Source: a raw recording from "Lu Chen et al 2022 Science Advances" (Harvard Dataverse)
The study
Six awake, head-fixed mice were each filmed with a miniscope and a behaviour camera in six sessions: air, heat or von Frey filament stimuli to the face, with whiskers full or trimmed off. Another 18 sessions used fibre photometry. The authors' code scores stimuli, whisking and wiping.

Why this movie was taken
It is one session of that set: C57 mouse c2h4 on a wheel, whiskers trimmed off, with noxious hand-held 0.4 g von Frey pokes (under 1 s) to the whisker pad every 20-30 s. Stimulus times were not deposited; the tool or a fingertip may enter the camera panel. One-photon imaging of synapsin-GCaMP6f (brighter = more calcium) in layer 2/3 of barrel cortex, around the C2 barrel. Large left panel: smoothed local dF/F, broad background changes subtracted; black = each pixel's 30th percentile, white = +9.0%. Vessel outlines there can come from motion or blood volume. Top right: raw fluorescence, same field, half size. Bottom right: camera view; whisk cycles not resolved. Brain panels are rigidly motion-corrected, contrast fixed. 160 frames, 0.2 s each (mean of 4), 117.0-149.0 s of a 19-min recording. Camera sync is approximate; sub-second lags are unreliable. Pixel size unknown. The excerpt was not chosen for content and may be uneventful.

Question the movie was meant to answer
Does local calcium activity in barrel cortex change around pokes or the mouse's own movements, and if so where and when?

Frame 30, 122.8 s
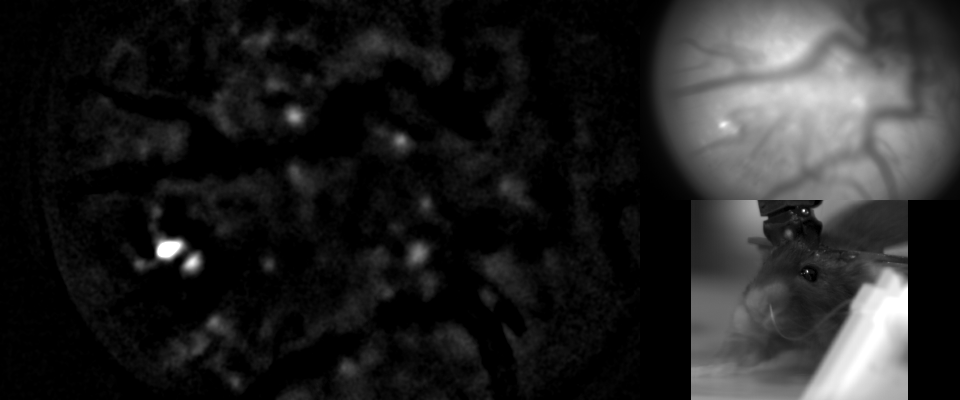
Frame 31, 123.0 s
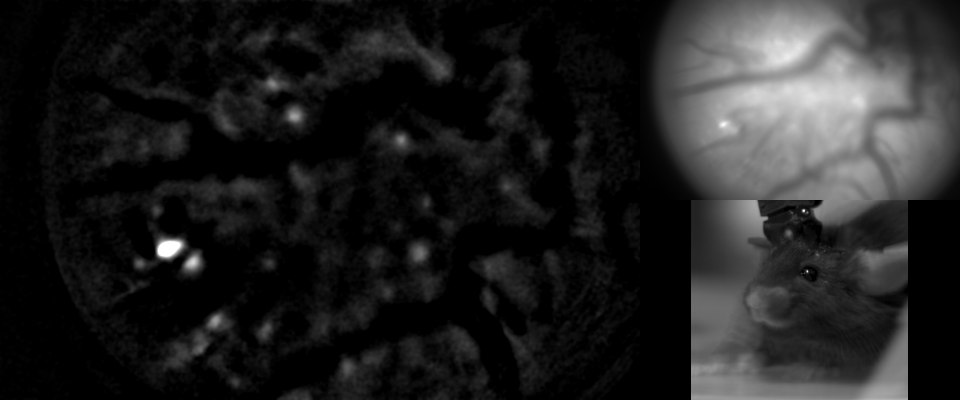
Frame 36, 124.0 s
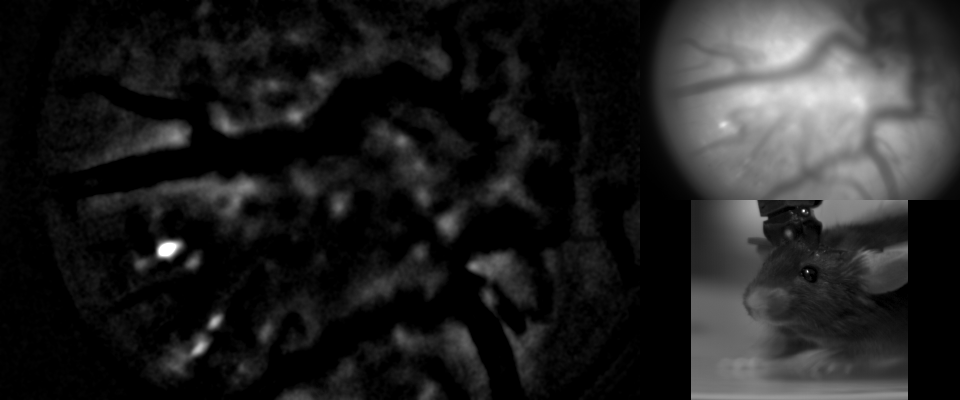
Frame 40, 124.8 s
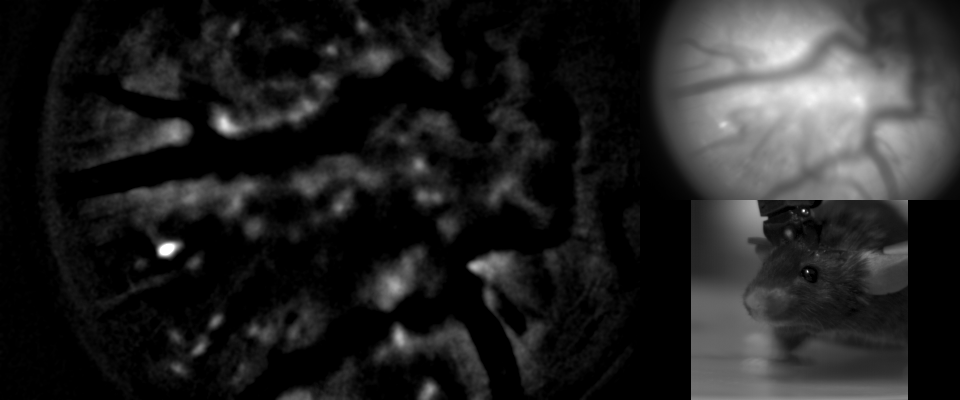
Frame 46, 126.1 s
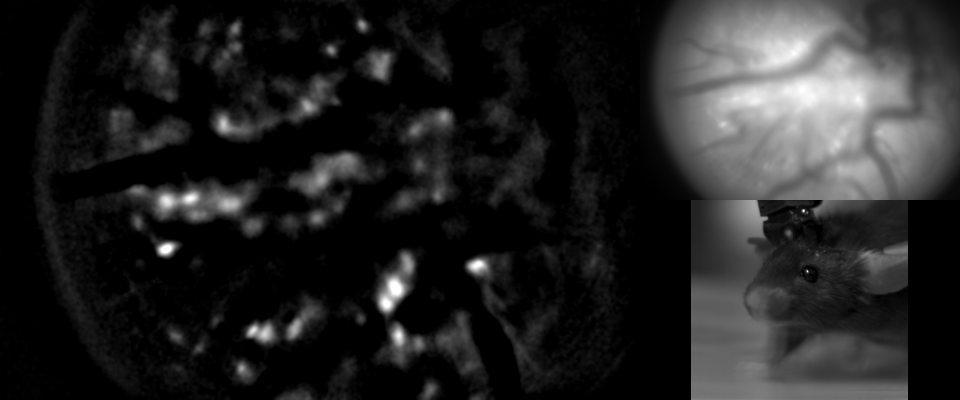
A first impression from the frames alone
A partly repeating set of sites follows both pokes and is weak during running. Seen or measured in the notes: of 19 sites gaining within two seconds of the second buckling, 13 had gained after the first, against about 7 expected. Several were weak during the run, when many other sites were active. One lower-edge site is lit near 123-124 s and again from 140.1-140.4 s. Inference: a poke- or wipe-related ensemble may be partly distinct from the running ensemble. The onset of that site relative to contact differs between pokes, which fits the reaction or arousal as well as touch. Many of these sources are elongated along one oblique direction near a faint small vessel, so shared optical effects could inflate the overlap.

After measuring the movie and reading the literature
Two face pokes light partly the same spots
In one of three mice tested, two painful face pokes 19 seconds apart were followed by a partly shared pattern of bright spots in touch cortex; it cannot be told apart from the mouse's own startle and wiping, and a set that stays out of running was not shown.

Two things speak against the finding at once: none of three other two-poke sessions (two mice) clearly repeats it, and the shared-site count rarely beats a time-shift null. In the left panel 28 of 42 poke 2 sites had also gained at poke 1, but 17.5% of arbitrary window pairs match that; in the raw panel 19 of 34 (p 0.25), though 4 of 8 among the strongest (p 0.004).

What remains is a graded resemblance in one mouse. Filaments bend on the face at frames 29-30 and 121-122, each with prompt forepaw movement. Across 258 compact sources the gain maps correlate at 0.43. None of 211 non-overlapping window pairs reaches this, although only 5-7 windows are independent. It exceeds every spatial shift and survives without the strongest sites (0.26), near-vessel sites (0.43) or the vessel signal (0.36). One spearman null maximum (0.48) and the regressed null maximum (0.46) exceed the observed values.

One lower-edge source is vivid: it peaks at both pokes and is nearly silent between.

Agreement is absent in the first 0.6 s and builds over 1-2 s, which favours the whole reaction. Yet at poke 2 several sources rise at 114-117, before visible paw movement; some do so before the tip is visibly on the pad, so touch, anticipation and approximate sync are all open.

Running is mixed. For weakness: poke 2 sites (>0.5%) have run onsets that are smaller, p 0.014 and 0.004 at two assumed decay times (p 0.086 at a third); run maxima 0.59 v 0.84% (>0.3%, p 0.044); poke 1 sites had 9 run onsets v 16.5 expected. Against: poke 2 sites had 17 v 16.2; shared sites were no dimmer than sites at neither poke (p 0.15-0.65, and 0.19-0.78 decay-corrected); the negative relation to the run is ordinary for late windows (59% as low); with only sites dark before the run, 9 sites remain, p 0.08. Shared sites did have a lower run rise (p 0.003 at >0.5%), but that measure includes decay from poke 1. A single run straight after a poke cannot settle it.

Processing: the left panel's floor, background subtraction and smoothing can create band-like gains beside darkening vessels; the unclipped raw panel reduces this but was still motion-corrected, averaged to 0.2 s and, here, band-passed. Processing is unlikely to make the bright transients, but may inflate weak overlap. A 32 s excerpt with two pokes limits everything.

Nearest opened work, PMC6565743, already describes L2/3 cells with differing touch and running modulation. Cause is untested; the source paper could not be opened.

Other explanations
1. Reaction or arousal alone (about 40%; one version of the best explanation). For: late agreement. Against: at poke 2 several sites, e.g. (213,322), (176,368), (182,356), (366,292), rise at 114-117, before visible paw movement at 121.
2. Touch/nociceptive input alone (about 15%). For: those rises. Against: some begin at 114-115, when the tip is not visibly on the pad, so stray-hair contact, anticipation or sync error are open; at poke 1 (213,322) waits about 5 frames after arrival. No light-touch control.
3. Vessel, focus or processing artefact as main cause (about 10%). For: vessels darken 6.6% and 2.5% after the pokes; no calcium-independent channel. Against: off-vessel r 0.43, vessel-regressed 0.36.
4. Chance co-fluctuation (about 20%). For: failed counts, no replication, few independent windows, large chance r elsewhere (to 0.78 over alignments). Against: 0 of 211 pairs, spatial null.
5. 'Weak in running' from fluorescence decay and from choosing sites by poke 2 (about 60% for that part). Against: some dimness remains in decay-corrected tests at two of three assumed decays.

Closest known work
NEAREST OPENED: PMC6565743 (passages). Same: awake running mice, barrel cortex L2/3, touch-responsive subsets; running raises most and lowers some cells; touch and locomotion modulation inversely correlated, especially in L5. Differs: wall touch by whiskers, no noxious poke. Left as new: only that two noxious face pokes with trimmed whiskers gave a similar pattern in one mouse.
PMC9243138 (passages): noxious and tactile input in barrel and dysgranular S1, von Frey on a depilated pad; differs: multiunit/single-unit responses, no ensemble v running test.
PMC6460949 (passages): L2/3 two-photon, repeated brush/press/pinch, selective cells; hind paw, anaesthetised.
PMC7665803 (abstract only): self-motion and touch in L5 barrel cortex.
Okada et al. 2021 (stable pain microcircuits in S1): only as a reference; not opened (a check failed).

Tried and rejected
Simple overlap count as proof: fails time-shift nulls except at >1% (8 sites). A few bright sites or the south-west cluster as sole driver: rejected. Vessel sites as sole driver: rejected. Rigid image shift: at most 0.25 half-size px over the movie. Immediate 0.6 s response: chance. Running-excluded set: not established. Replication: not found. Tests that the claim needs and that cannot be run: all pokes of the session, spontaneous wipes, isolated runs, light touch, a calcium-independent channel.

